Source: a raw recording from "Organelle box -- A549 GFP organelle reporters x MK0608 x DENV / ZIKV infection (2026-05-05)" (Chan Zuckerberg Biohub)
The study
Live A549 human lung adenocarcinoma cells carry one GFP organelle marker and one mCherry virus reporter. Wells combine the antiviral MK-0608 (blocks viral genome replication) or its solvent DMSO with no infection or the virus matching the reporter. With this marker, the filmed conditions are uninfected with DMSO, uninfected with MK-0608 (30 uM), and Zika with DMSO.

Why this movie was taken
It is one of 16 fields of well G2, uninfected with DMSO, a control; it was not chosen for what it shows. Top left: GFP-G3BP1, a stress granule marker (maximum projection, perhaps not the cells' whole depth). Top right: label-free phase, one plane. Bottom left: mCherry pAL17, a ZIKV translocation sensor; from general knowledge, such sensors are anchored in the endoplasmic reticulum and move to the nucleus once cut by the viral protease. Bottom right: merge, GFP green, mCherry magenta. Spinning-disk confocal, 0.353 µm per pixel. Only 4 frames, at 0, 6, 12 and 18 h after the first, so cells can move, divide or detach unseen. Fluorescence has gamma 0.7 and fixed contrast, and the brightest parts can saturate; bleaching, drift and focus are uncorrected.

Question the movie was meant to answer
Without virus or antiviral, how are G3BP1 and the sensor distributed, and do they or the cells change over 18 h?

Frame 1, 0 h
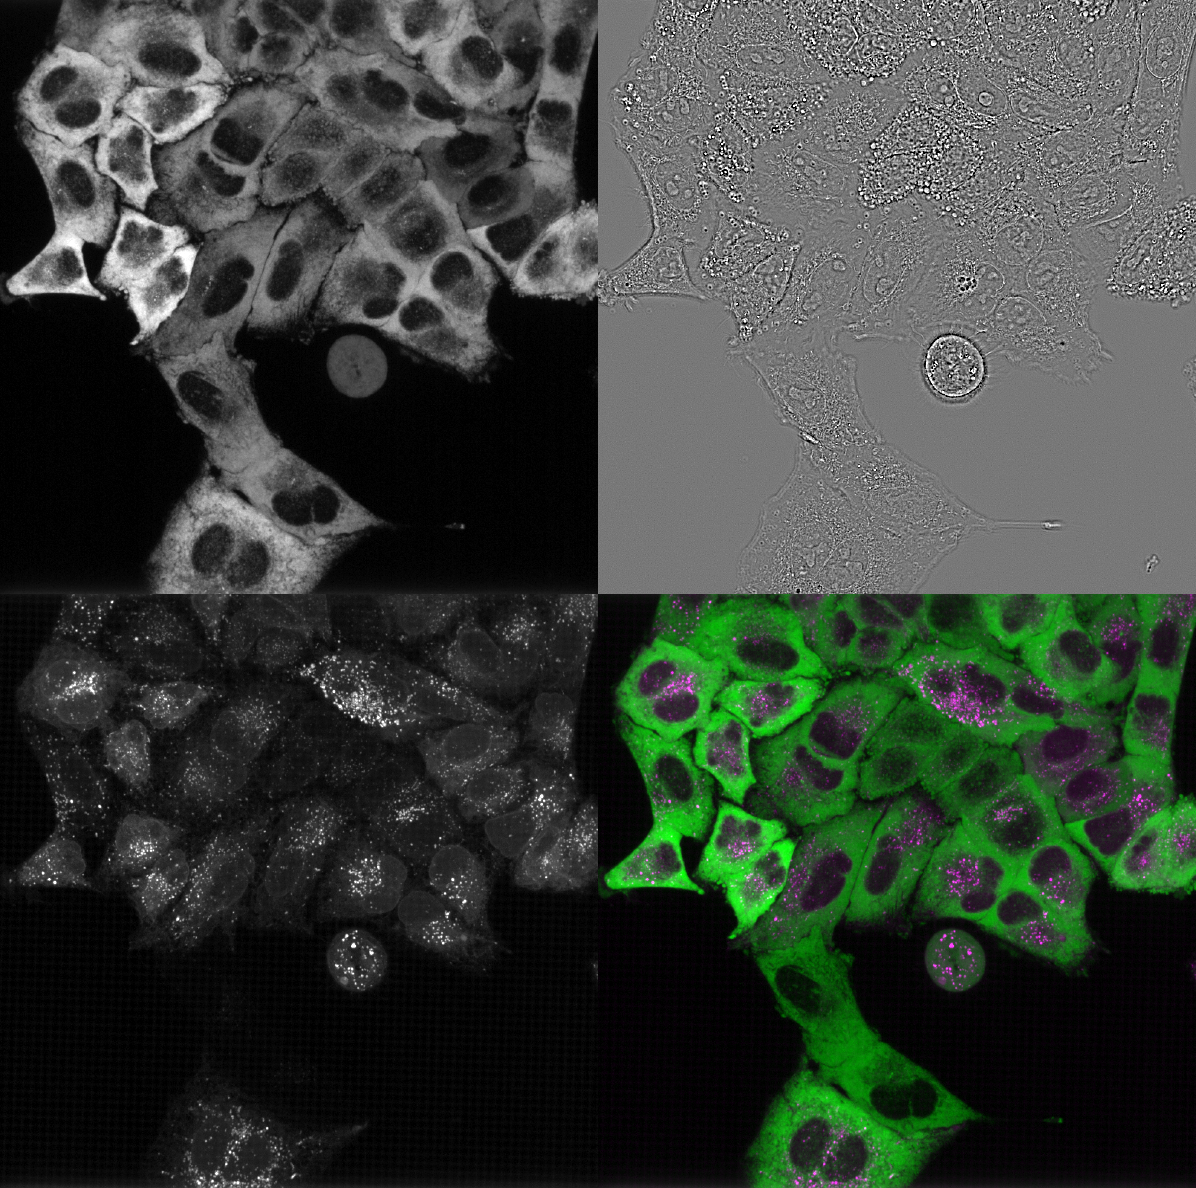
These A549 epithelial cells are growing as a cohesive island with a free edge, and they report on two parts of the infection response. G3BP1 is an RNA-binding protein that normally stays dispersed in the cytoplasm. When stress stalls translation, it condenses with untranslated mRNA into stress granules. The pAL17 sensor should stay out of the nucleus until Zika protease cuts it. With neither virus nor drug, this field sets the baseline for both.

The cells look unstressed: G3BP1 fills the cytoplasm smoothly and is largely kept out of the nuclei. A few cells hold one or a few tiny dots beside the nucleus, far from the many granules of a stress response. The G3BP1 level differs from cell to cell, probably through unequal expression. Several cells appear to hold two nuclei.

The sensor varies more, and two cells in the strand leading off the island show almost none. Elsewhere its brightest signal is in puncta, often beside the nucleus. These may be lysosomes, where mCherry resists degradation, or aggregates. Between the puncta a fainter cytoplasmic haze ends in a thin rim around many nuclei, as expected if part of the sensor sits in the endoplasmic reticulum, which is continuous with the nuclear envelope. The nuclei carry a haze about 0.8 times as bright as the diffuse signal just outside, so weak nuclear signal here cannot mean viral cleavage.

One rounded cell beyond the island's edge has G3BP1 throughout and no dark nucleus, with a narrow dim patch at its centre. It is probably in mitosis, its nuclear envelope broken down, although a detaching cell could also round up.

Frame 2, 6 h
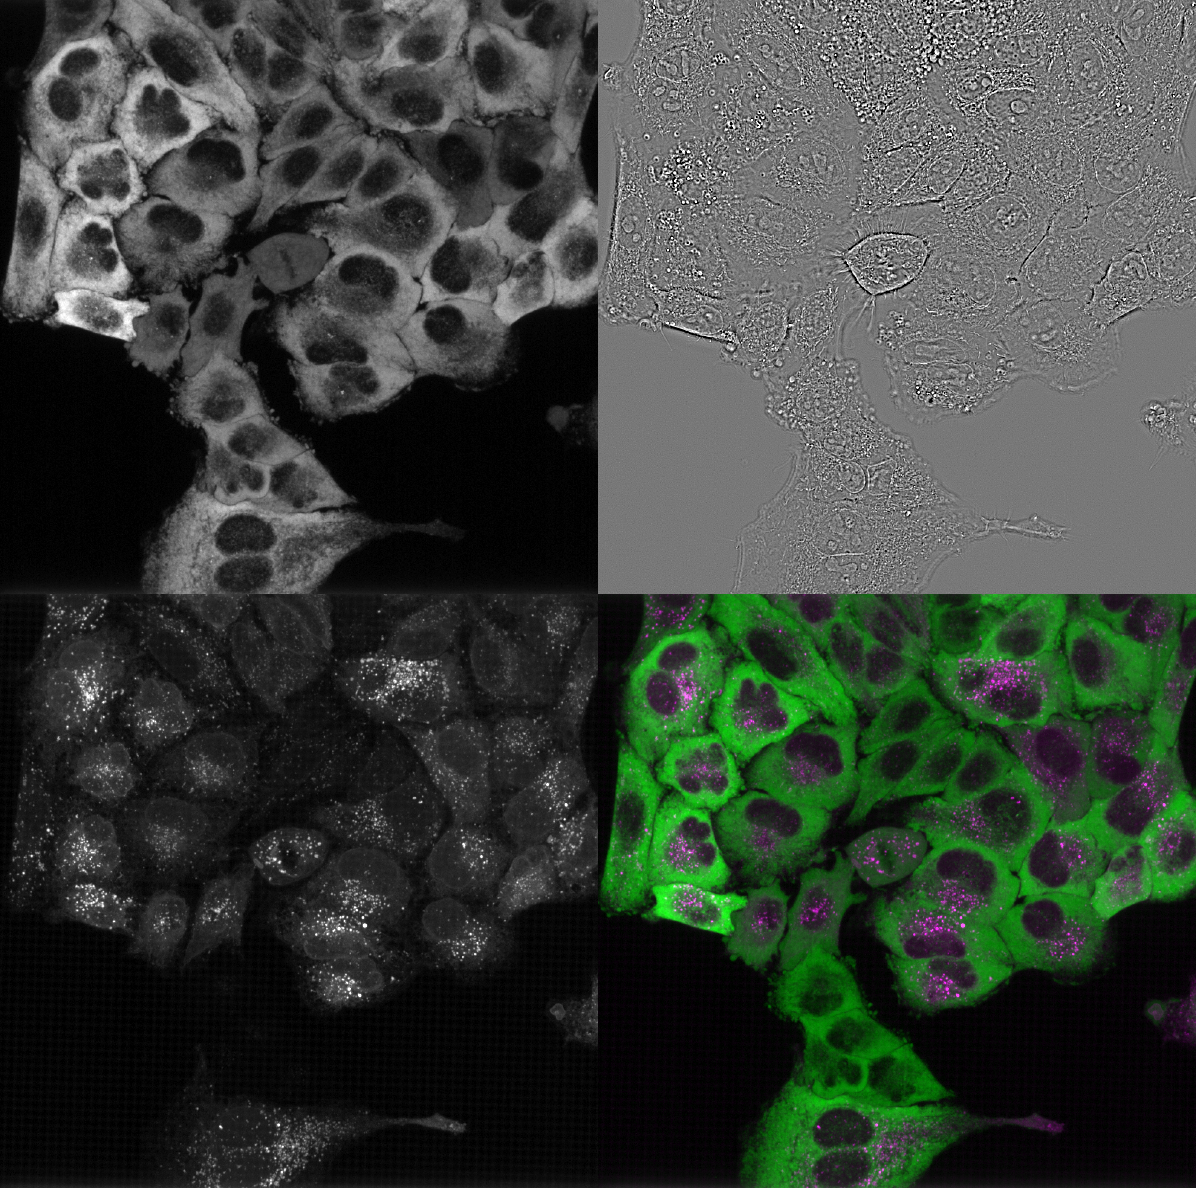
The island is proliferating and rearranging while staying unstressed, as an untreated control should. In the sensor-poor strand, two cells have given way to about four smaller ones, and all still lack sensor. This suggests that both divided unseen and that the daughters inherited the missing expression, although one of the two already had a deeply cleft or double nucleus at 0 h. The large binucleate cell below kept both nuclei and has lengthened its short sensor-positive process into a long one.

A cleft has opened inside the island, and a partly rounded cell beside it is probably in metaphase. G3BP1 floods it with no nuclear exclusion, except for a dim bar where condensed chromosomes would lie, and the sensor puncta keep clear of the zone around that bar, as membranes do around a spindle. Phase shows thin fibres around it that look like retraction fibres, which keep a rounding cell anchored. This likeness supports calling the earlier rounded cell mitotic; that cell is no longer where it was, and its fate cannot be traced.

G3BP1 remains dispersed without obvious stress granules, with only the same sparse tiny dots. The sensor stays mostly in puncta, with no clear nuclear shift.

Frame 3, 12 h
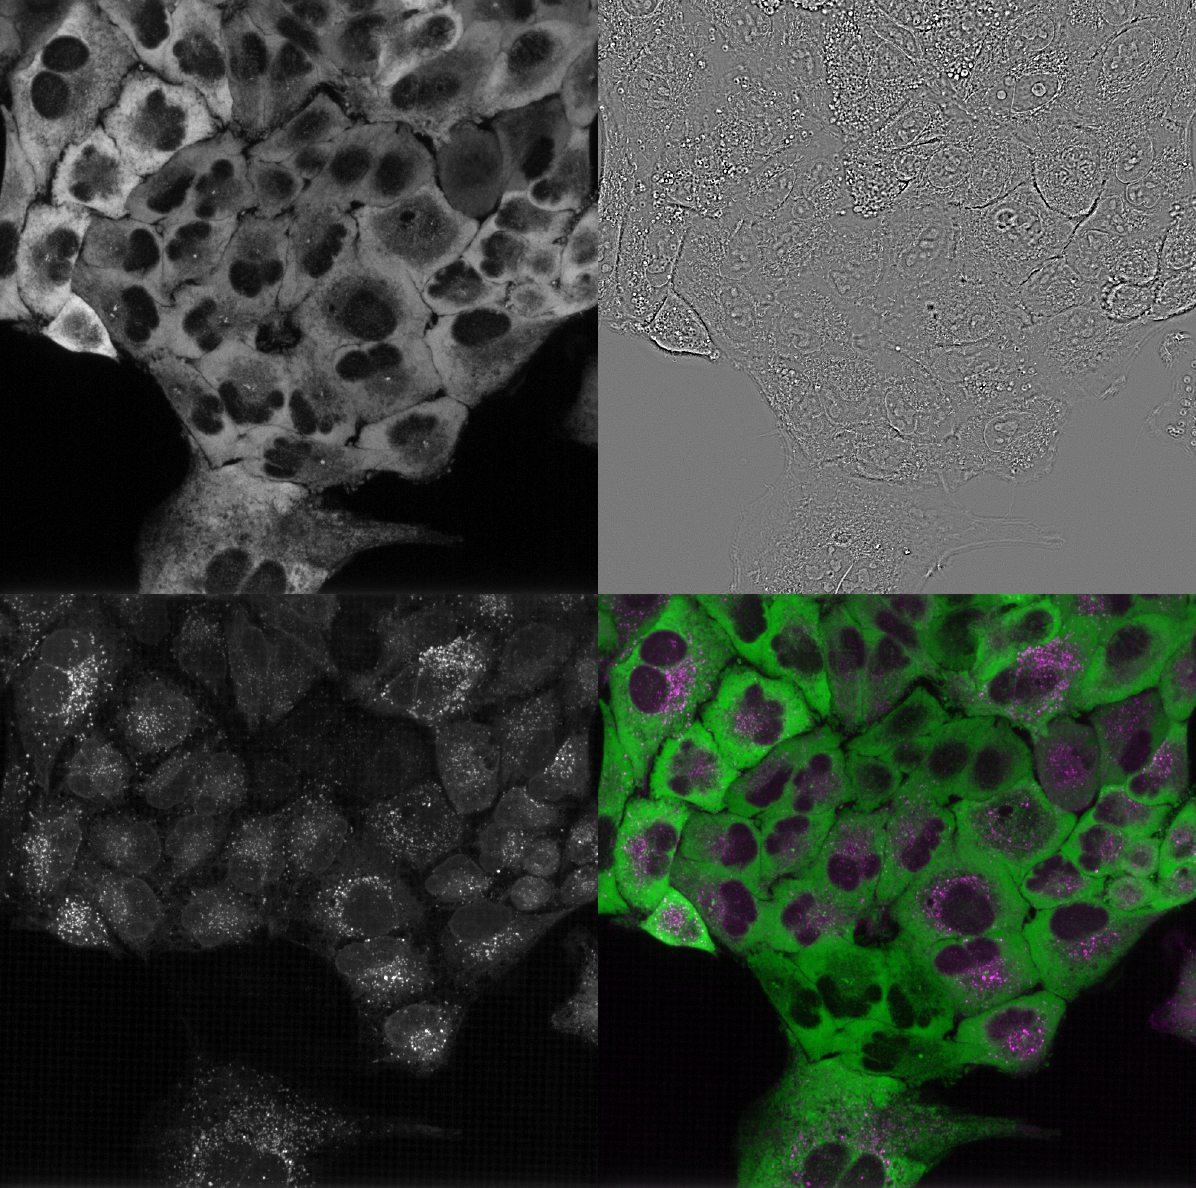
The island has become more continuous: cells have crowded and spread into most of the cleft, leaving only a small gap. The metaphase-like cell is gone. Where it and its neighbours stood, five cells have given way to eight, several lying as similar-sized pairs. Three unseen divisions, one of them completing the metaphase seen at 6 h, would account for this, although migration could also contribute.

The four sensor-poor cells are now broader and flatter, with lobed nuclei as some already had at 6 h, and have joined the island's free edge. They still lack sensor beside sensor-positive neighbours, so the lack is probably a stable expression difference. The large binucleate cell keeps both nuclei.

Toward the other side of the island, a smooth-edged cell has lost clear nuclear exclusion of G3BP1, so it may be entering mitosis.

G3BP1 stays diffuse. Some cells show one or two tiny dots, as in the earlier frames, unlike the many granules of a typical stress response. Sensor puncta look finer or dimmer in places, perhaps through dilution by division or bleaching, without clear nuclear accumulation.

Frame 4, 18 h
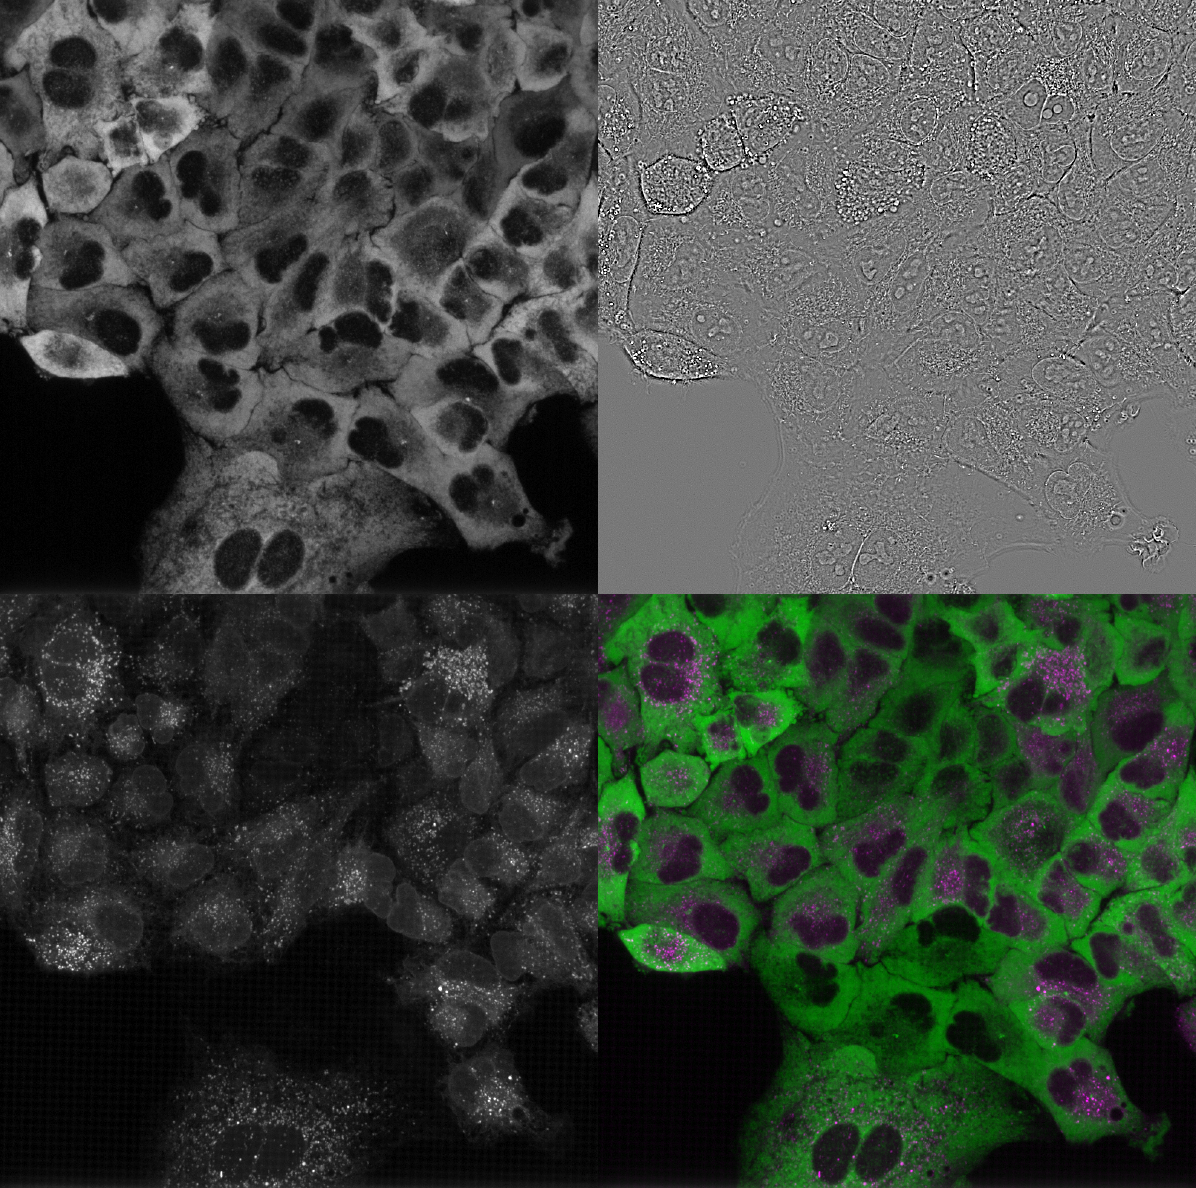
The island keeps proliferating and closing its gaps without a visible stress response. Its small internal opening has sealed, and the large binucleate cell has replaced its narrow process with a broad sheet against its neighbours, still holding two nuclei. The smooth-edged cell is gone, and two narrower, sensor-positive cells lie near its place, which fits division but does not prove it. A G3BP1-rich cell near the other flank has likewise probably become two. Its compact neighbour has lost clear nuclear exclusion of G3BP1; it may be entering mitosis, or thicker cytoplasm may hide the nucleus in projection.

The four sensor-poor cells have spread apart and still lack sensor: three lie along the border with the binucleate cell's sheet and one sits a row further into the island. This strengthens the case for a stable expression difference, because they keep it as they mix with sensor-positive neighbours.

G3BP1 remains diffuse, apart from the same sparse tiny dots beside some nuclei. Sensor stays mainly punctate, and the nuclear haze remains weaker than the diffuse signal just outside, as at 0 h, so there is no nuclear shift. Cells covered about 61% of the field at 0 h and cover about 82% now. This baseline therefore combines active growth with stable reporter patterns and wide cell-to-cell variation.

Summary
A549 cells keep G3BP1 dispersed while translation runs normally; stress would condense it with stalled mRNA into granules. The pAL17 sensor should report Zika protease by moving to the nucleus, as a published ER-anchored dengue reporter does [PMC9640912]. Without virus or drug, neither switch visibly operated here, while the cells grew and rearranged. At 0 h the epithelial island had a trailing strand, diffuse cytoplasmic G3BP1 and mostly punctate sensor. By 6 h two sensor-poor strand cells had given way to about four, probably through unseen division, and a cleft had opened beside a probable metaphase cell in which G3BP1 surrounded a dim chromosome-like bar. By 12 h that cell was gone, crowded cells had nearly filled the cleft, and five cells there had become eight. By 18 h the gap had closed and a large binucleate cell had spread broadly against the island, its two nuclei present in every frame. Six-hour intervals hide the divisions themselves and leave migration as a partial explanation for local increases.

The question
The movie answers this well for lasting changes. All four frames show G3BP1 dispersed in the cytoplasm and mostly excluded from nuclei, except in rounded or compact cells, some probably mitotic. Sparse tiny dots are present from 0 h (about 24 in the field, 34 at 18 h as cells increase). In two Zika fields the same count rises from 30 to 243 and from 30 to 443, so no lasting granule response appears here, although brief granules could be missed. The sensor stays mainly in puncta, with a thin rim at many nuclei, and its level varies widely. Its diffuse nuclear signal is about 0.8 times that just outside the nucleus at every time, as in sister control fields, whereas the Zika fields rise from about 0.8 to above 2. A substantial nuclear shift is therefore excluded for most cells. Mean G3BP1 brightness falls by about a quarter and sensor by about a tenth; the other untreated fields dim too, so bleaching, dilution or cell spreading is likelier than a local response. Cell cover clearly grows, from about 61 to 82% of the field.

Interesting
Lobed nuclei are present from 0 h and remain common, including in the sensor-poor cells, some with a G3BP1 dot near the notch. Recent division, crowding or chromosome errors could shape them, and the dot might lie near the centrosome. The dots also occur in cells without sensor, so they are not leakage of sensor signal. I am confident of the lobes, unsure of the cause. Frequent DNA and lamin imaging, with pericentrin staining, would test this.

The large binucleate cell spreads without visibly dividing while neighbours apparently multiply, and a second binucleate cell in the island also appears to keep both nuclei in every frame. They may be tetraploid and arrested: in A549 cells, blocked cytokinesis activates p53 and p21 [PMC5287111]. Still, 18 h is too short to be sure. DNA content, p21 staining and longer tracking would tell.

A sensor-weak group inside the island includes cells packed with refractile vesicles in phase, at 0 h and again around the same place later. Those vesicles therefore probably are not the sensor puncta; they could be lipid droplets or lamellar bodies. I am moderately sure of the mismatch. Neutral-lipid dye, LAMP1 and ABCA3 staining would identify both compartments.

